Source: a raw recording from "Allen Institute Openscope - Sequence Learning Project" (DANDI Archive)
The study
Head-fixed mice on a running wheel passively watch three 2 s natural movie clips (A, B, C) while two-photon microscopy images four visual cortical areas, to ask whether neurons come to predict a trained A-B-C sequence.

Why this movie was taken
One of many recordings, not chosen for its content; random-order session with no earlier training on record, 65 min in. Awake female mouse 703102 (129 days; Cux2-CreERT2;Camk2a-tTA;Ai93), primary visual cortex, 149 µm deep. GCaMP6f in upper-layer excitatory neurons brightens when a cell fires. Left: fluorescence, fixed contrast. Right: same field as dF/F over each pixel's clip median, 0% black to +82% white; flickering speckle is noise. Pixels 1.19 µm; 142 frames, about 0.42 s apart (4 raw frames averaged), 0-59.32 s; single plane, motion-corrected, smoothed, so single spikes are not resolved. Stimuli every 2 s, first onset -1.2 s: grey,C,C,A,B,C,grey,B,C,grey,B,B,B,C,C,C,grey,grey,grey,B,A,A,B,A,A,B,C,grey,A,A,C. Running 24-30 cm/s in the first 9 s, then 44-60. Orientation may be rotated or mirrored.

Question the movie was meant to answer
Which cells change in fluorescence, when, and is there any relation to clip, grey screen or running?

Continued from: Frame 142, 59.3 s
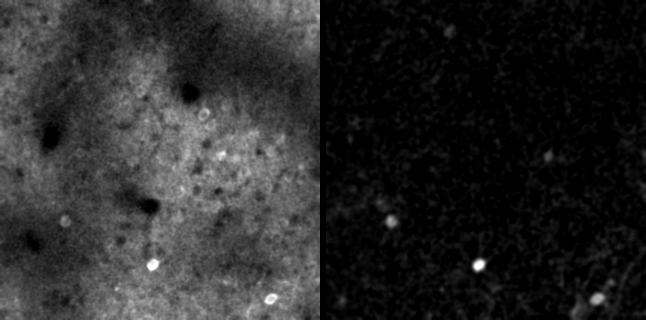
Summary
Layer 2/3 pyramidal neurons fire sparsely here: a few cells burst, calcium brightens GCaMP6f, and the signal fades as others take over. At 0.0 s, in grey, several sites were already active. Firing then passed between small groups through C, A and B, with strong bursts midway through B at 8.0 s.

Many of these cells recur at the same place and clip time. In B, one cell fired 0.8–1.3 s after onset in all eight clips (weakly in the first) and another, in dim tissue, at 1.4–2.0 s in seven. A perivascular neuron fired late in all eight fully seen C clips, and a field-edge soma peaked just as or after each ended. A recruited an early group at 39.1–39.5, 41.2, 47.1, 55.1 and 57.2 s, but hardly at 5.0 or 45.0 s, and often ended almost silent, as at 42.5 s. An edge neuron fired in every grey. By 59.3 s, in C, a few somata were bright again. Passing image features probably drive much of this turnover, but trial-to-trial variability and spontaneous firing also contribute.

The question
Largely answered for a few cells. Small, changing sets brighten, and some recur with a clip: the mid-B then late-B pair (13.9–14.3, 21.9–22.7, 37.9–38.7 s), the late-C cell (2.5, 4.2, 10.5, 16.4, 26.5, 28.2, 30.3, 52.6 s) and the early-A group. The edge neuron rose as the first grey ended (0.8 s), then 0.6–1.5 s into each later grey period, and not when a clip followed C, so the end of C alone does not trigger it. Late-C, early-A and grey responses survive shuffling of the stimulus labels. No positive relation to running appears: its doubling near 9 s brought no immediate population rise, and near-silence and strong firing both occurred at high speed. Subtler gain effects are untested. A diffuse background rise recurs early to mid B and at A onset, without movement of the cells; similar rises in other mice and areas point to screen light plus neuropil. Trials are few, and only one session is seen. Sequence prediction cannot be judged here.

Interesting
1. The edge neuron was quiet 0.8 s into the long grey, then saturated for over 4 s and shut down in B. It may be released from suppression by visual contrast, though its delay suggests a slow process. I am fairly sure of its link to grey, less of the cause. Every later grey period began after C. Test: grey after each clip, varied duration and contrast.

2. The soma bordering the dim tissue was raised in grey from 31.6 s, but the same soma is also raised early in B at 19.4 s and early in C at 24.8 and 50.9 s. This makes me doubt a specific grey link; it may be broadly tuned or follow arousal. The position match is good, the cause a guess. Test: many repeats with pupil and running recorded.

3. Dendrites lit only briefly beside some bursting somata (8.0, 16.4, 26.5, 30.3 s), and at 8.4 s they faded before the soma. Back-propagating spikes with faster dendritic clearance are likely, but noise could mimic this. Test: faster multi-plane imaging with somatic recording.

